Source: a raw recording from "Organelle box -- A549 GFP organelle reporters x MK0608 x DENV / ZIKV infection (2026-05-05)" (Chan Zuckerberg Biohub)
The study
Live A549 human lung adenocarcinoma cells carry one GFP organelle marker and one mCherry virus reporter. Wells combine MK-0608, an inhibitor of viral genome replication, or its solvent DMSO with no infection, DENV or ZIKV.

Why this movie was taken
It is one of 16 fields of well C2, uninfected with DMSO, the vehicle control; with this marker, the record lists only this well and an uninfected MK-0608 well (C3, 30 µM). Top left: GFP-TOMM20, mitochondrial outer membrane, maximum projection that may not span the cells' depth. Top right: label-free phase, one plane. Bottom left: mCherry pAL40, DENV infection sensor; from general knowledge, such sensors are anchored in the endoplasmic reticulum and enter the nucleus once cut by the viral protease. Bottom right: merge, GFP green, mCherry magenta. Spinning-disk confocal, 0.353 µm per pixel. Only 4 frames, 0, 6, 12 and 18 h after the first, so cells can move, divide or detach unseen. Fluorescence is reduced in size, gamma 0.7, fixed contrast; bright parts can saturate. No bleaching, drift or focus correction. Fields of one well may overlap.

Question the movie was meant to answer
Without virus or drug, what do the mitochondria, the sensor signal and the cells look like over 18 h, and what, if anything, changes?

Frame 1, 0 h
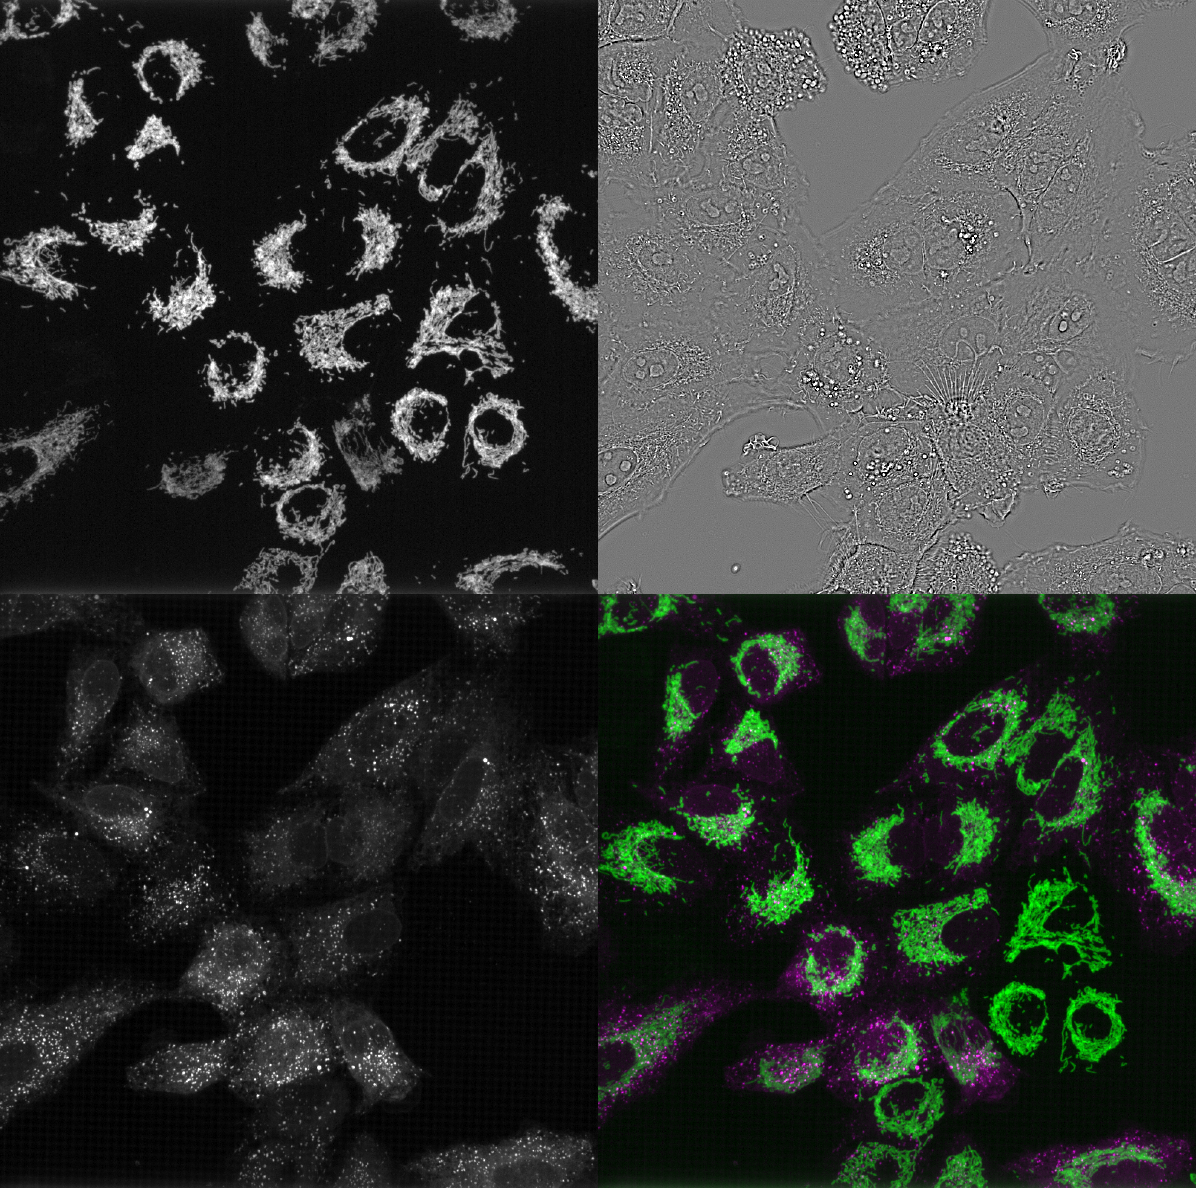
These A549 lung carcinoma cells are growing as a flat, incomplete epithelial sheet, spread and attached, with about a sixth of the substrate still open and no obvious rounded mitotic cell. GFP-TOMM20, part of the import machinery of the outer membrane, outlines their mitochondria. In cells generally, motors carry mitochondria along microtubules while fusion and fission remodel them. Here most cells hold a dense, interwoven network against the nucleus, as a ring or one-sided crescent, with short separate mitochondria reaching the thin periphery. That looks like a healthy resting arrangement, though TOMM20 does not report membrane potential. A few cells are dimmer, and at least three cells near the left border, plain in phase, show neither reporter, so their mitochondria cannot be judged.

The sensor should remain on ER membranes unless dengue protease cuts it. Accordingly, mCherry is faint through the cytoplasm, outlines some nuclear envelopes, and in most cells is weaker over the nucleus. A few compact cells, however, carry smooth nuclear mCherry at or above the level of nearby cytoplasm, without any virus. Bright puncta are perhaps sensor in lysosomes, where red fluorescent tags can accumulate (PMC10085801), so puncta alone cannot mean infection. Three neighbouring cells with strong TOMM20, the largest with several nuclear lobes, have almost no sensor and could not report cleavage.

Some cells at island edges are packed with refractile granules, possibly lipid droplets or lamellar-body-like vesicles. One adjacent pair of nuclei has mitochondrial crescents on opposite outer sides, either recent daughters or a binucleate cell.

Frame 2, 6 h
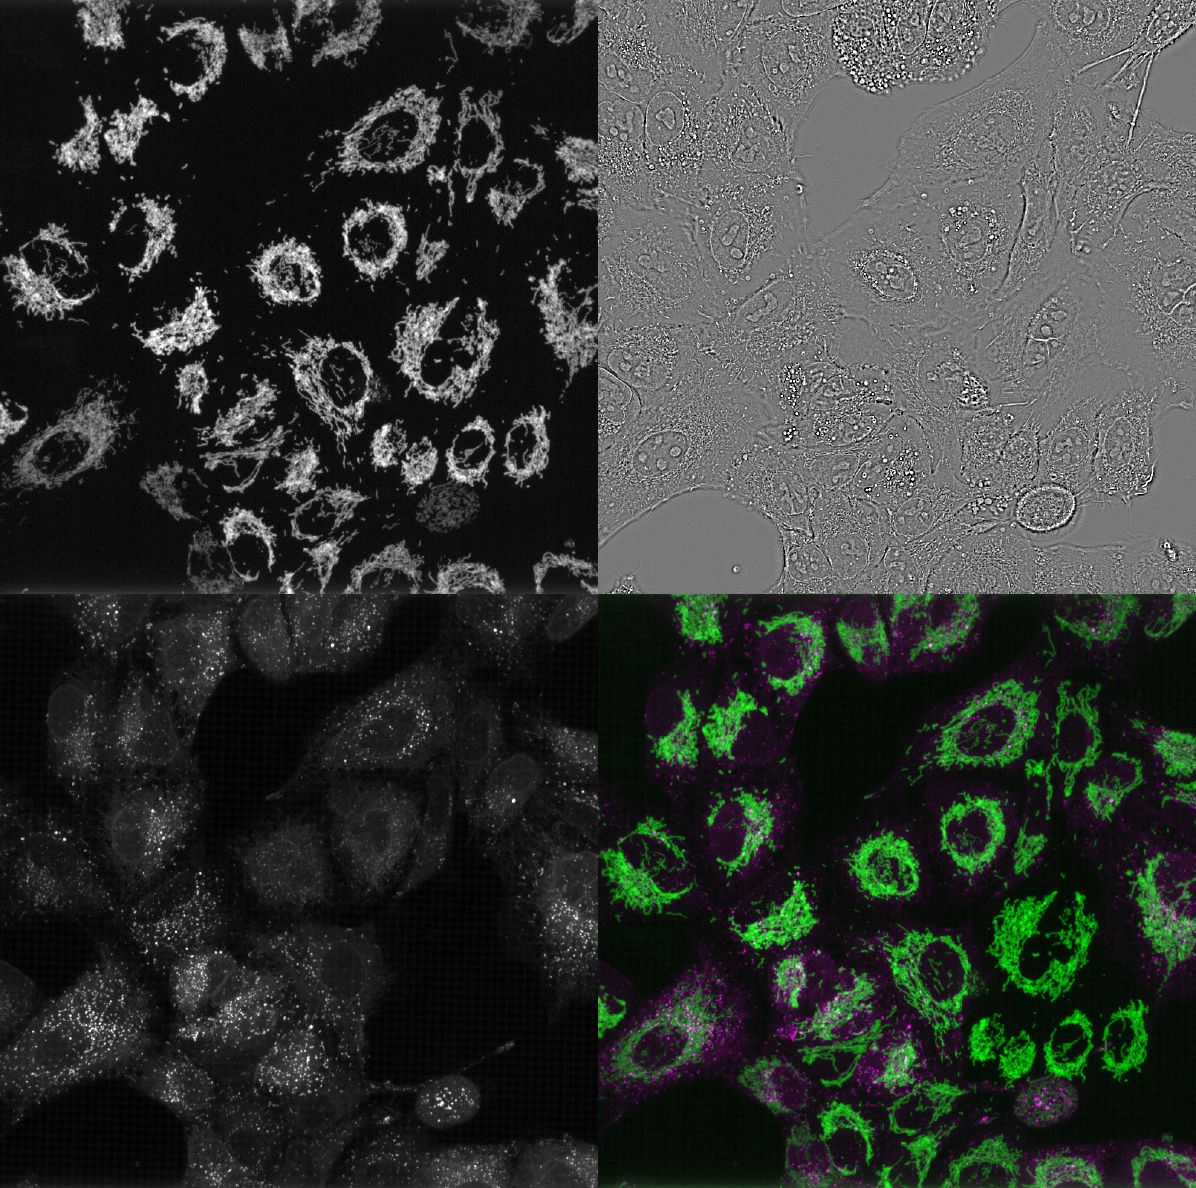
The sheet is proliferating and rearranging while mitochondria stay healthy-looking. Where two sensor-negative cells with ring-shaped networks sat beside a larger third, there are now four smaller cells beside one large one, still with strong TOMM20 and almost no mCherry. Probably both divided unseen and passed on the missing reporter, though migration could contribute. Open substrate has shrunk to about 9% of the field, roughly half of what it was.

One dim-TOMM20, puncta-rich cell has rounded up with thin trailing processes. It is probably the one seen nearby earlier, which was already drawing in a margin and leaving a fan of retraction fibres. Its mitochondria are short and scattered throughout. Rounding and short mitochondria would fit mitosis, but both mitochondria and sensor puncta run through the cell's centre, without the clearing that condensed chromosomes and a spindle usually make. Temporary rounding during migration, or early detachment, is at least as likely.

The nuclear pair with opposed crescents now lies in two apparently separate cells, each with mitochondria encircling its nucleus, which favours recent daughters over a binucleate cell. The sensor remains mainly cytoplasmic and punctate. A few nuclei again carry weak, smooth mCherry with a brighter rim, as they did at the start, so this gives no sign of new cleavage.

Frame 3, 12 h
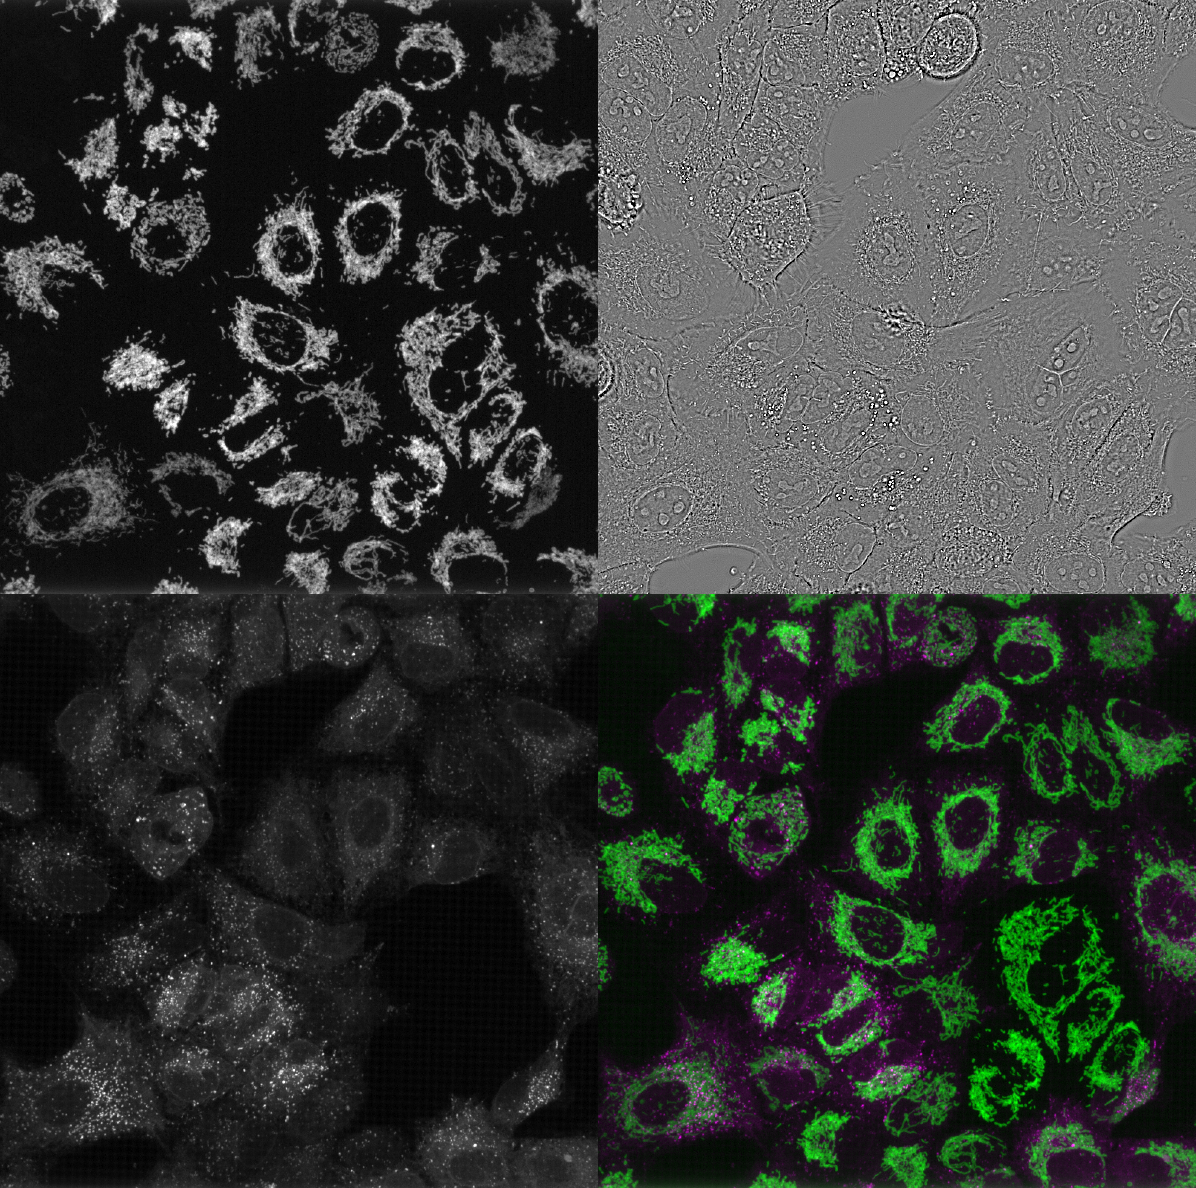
The sheet keeps proliferating and closing its gaps, with only about 3% of the substrate still open and no sign of drug- or virus-like damage. Two new cells look mitotic: one rounded at the upper gap, and one in the upper-left island drawing in its edges on retraction fibres. In both, TOMM20 shows short mitochondria dispersed around a central clearing, and mCherry is also excluded there. Condensed chromosomes and spindle probably displace mitochondria and ER, although chromosomes are unlabelled. In other cells, Cdk1/cyclin B1 phosphorylates Drp1 early in mitosis, and mitochondria fragment (PMC3542011). Two more rounded cells are cut off by the left border and cannot be staged.

The dim, puncta-rich cell that was round at 6 h now appears as one elongated, attached cell beside the sensor-negative group. With no clear sister, this favours temporary rounding during migration over detachment or mitosis.

The four small sensor-negative cells have spread and enlarged. Their large neighbour remains undivided; mitochondrial threads lie in clefts between its nuclear lobes, suggesting a multilobed or multinucleate cell. Elsewhere mCherry stays mainly cytoplasmic and punctate, with weak nuclear signal in some cells as before, so there is still no evidence of cleavage. The brightest puncta now cover about a third less area than at 6 h, while the diffuse sensor signal has not fallen, so the change is in the puncta rather than a loss of sensor everywhere.

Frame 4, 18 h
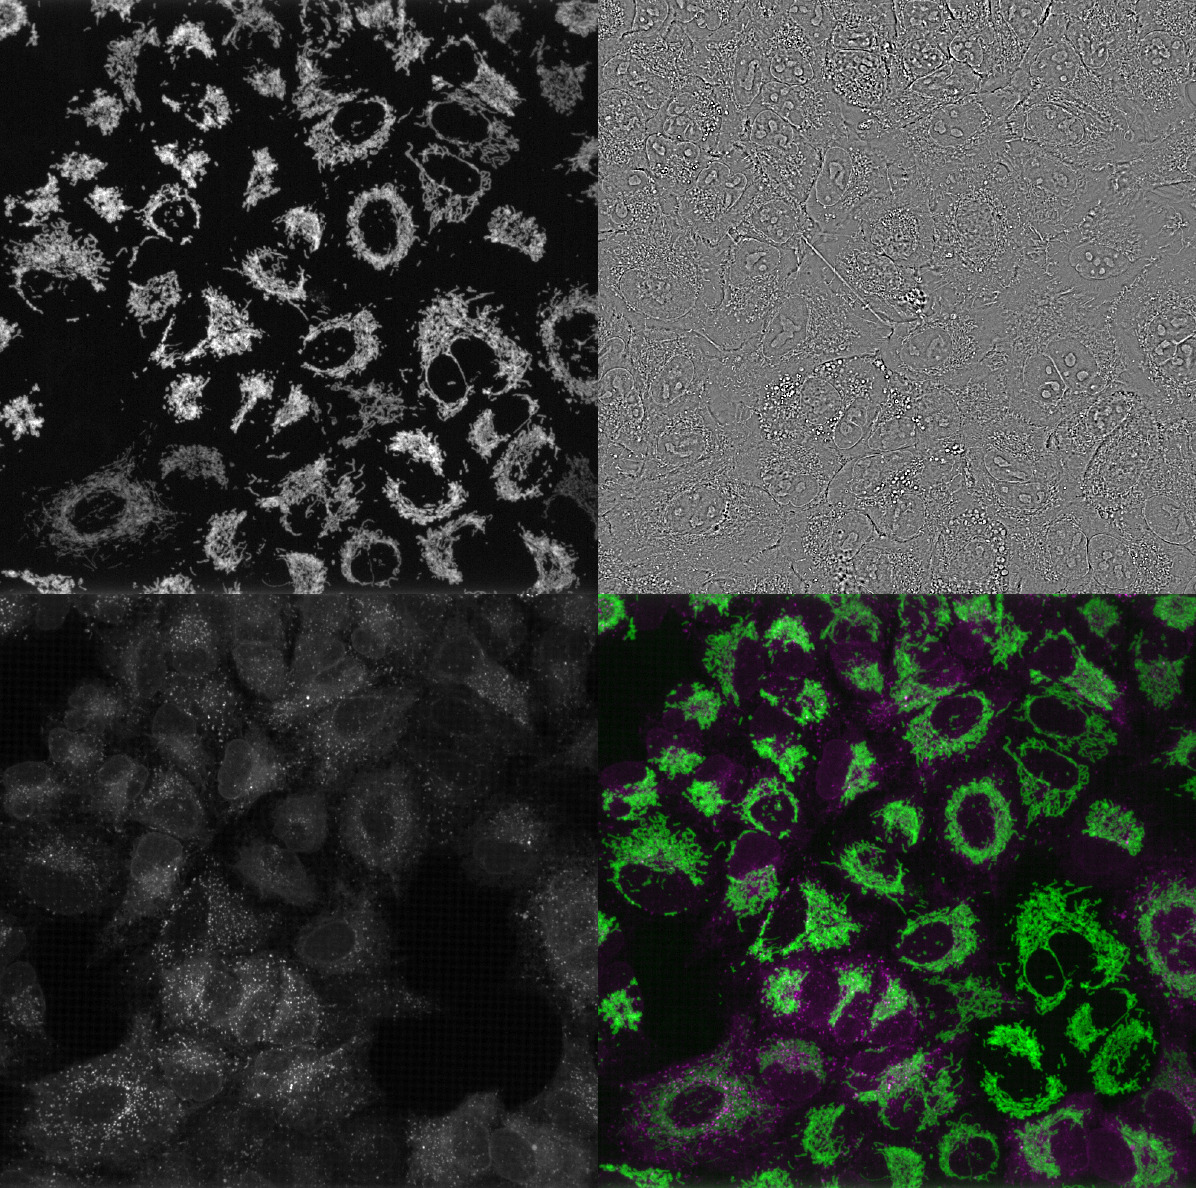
The sheet has reached confluence across essentially the whole field: division, spreading and probably migration have closed the upper gap, and no mitotic-looking cell remains. Both cells with cleared centres at 12 h have flattened, and smaller cells with compact networks lie near the upper-left one, fitting completed mitosis, though the sisters cannot be assigned securely. In mid-sheet, one ring-network cell appears replaced by two smaller ones, probably another unseen division.

In the crowded areas mitochondria lie in small, tight caps on one side of the nucleus, probably because the cells have less room to spread. One-sided networks are not more common than at the start, however: in both frames the network typically borders a little over half of the nuclear rim. The networks stay filamentous, without general fragmentation. Mitochondria now encircle one nuclear lobe of the large sensor-negative cell, supporting a multilobed or multinucleate state.

Several compact upper-left cells carry smooth, faint mCherry over their nuclei. Without virus this cannot report dengue protease; cell thickness or freed sensor fragments could explain it, and plain mCherry has been reported in nuclei of uninfected HeLa cells (PMC13399571). The brightest sensor puncta now cover about 60% less area than at 0 h, although diffuse mCherry is no weaker. Cells densely packed with large refractile granules are fewer than at 0 h, perhaps because they have flattened or used up lipid stores.

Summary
Uninfected A549 cells grew from separate islands at 0 h to a confluent sheet at 18 h through division, spreading and probably migration; open substrate fell from about 17% to 9%, 3% and none. In each labelled cell the TOMM20-labelled mitochondria mostly formed a filamentous network around or beside the nucleus. Microtubule motors, fusion and fission are known to maintain such networks.

A dim-TOMM20 cell rounded at 6 h with short mitochondria but no central clearing, and a likely match had re-spread at 12 h without a clear sister, so temporary rounding is more likely than mitosis. At 12 h, two cells with cleared centres ringed by mitochondria were probably mitotic, and both had flattened by 18 h. Networks became smaller and tighter with crowding, but one-sided caps were already as common at 0 h.

The sensor stayed mainly cytoplasmic and punctate, and a few nuclei carried faint, smooth mCherry in every frame. The two smallest sensor-negative mitochondrial masses flank two adjacent nuclei at 12 and 18 h, fitting sister cells, although a binucleate cell is not excluded.

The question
Largely answered for appearance. All four frames show attached, growing cells with filamentous mitochondria and no general fragmentation, swelling or widespread loss. What changes is density, transient rounding (6 and 12 h) and the sensor puncta: the brightest puncta cover about 60% less area by 18 h. The same decline, by roughly 20–55%, appears in three other DMSO fields and two MK-0608 fields, including one confluent throughout, so it belongs to the baseline and does not need gap closure. Diffuse mCherry does not fall, so uniform bleaching alone does not explain it; turnover, or bleaching of old puncta while fresh sensor is made, could. TOMM20 brightness falls slightly in all these fields too. Weak nuclear mCherry is also baseline, so infection needs a stronger nuclear rise than this. Six-hour gaps leave divisions and lineages unseen, TOMM20 does not report mitochondrial function, and without a vehicle-free well a DMSO effect cannot be excluded.

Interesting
1. The large sensor-negative cell has a multilobed or multinucleate interior from 0 h, with mitochondria threading its clefts at 12 h and encircling one lobe at 18 h. A sensor-positive neighbour at the right edge shows similar clefts in all four frames. Failed cytokinesis could cause this. Confidence: moderate for lobing, low for cause. Test: DNA and lamin labels, z-stacks, imaging every few minutes.

2. A sensor-negative group persists for 18 h with strong TOMM20, and a few cells near the left border lack both reporters. Heritable silencing or loss would make the first invisible to infection scoring and the second invisible to mitochondrial scoring as well. Confidence: high for missing signal, low for cause. Test: sort and regrow them, measure the transgenes and their RNA, then infect and stain viral protein.

3. Refractile granules vary sharply between neighbours, and densely packed cells at island edges become rarer as the sheet closes. They could be lipid droplets or lamellar-body-like stores, consumed or dispersed as cells spread; flattening could also make them less conspicuous. Confidence: moderate for the change, low for identity. Test: neutral-lipid, LAMP1 and ABCA3 labels at controlled densities.

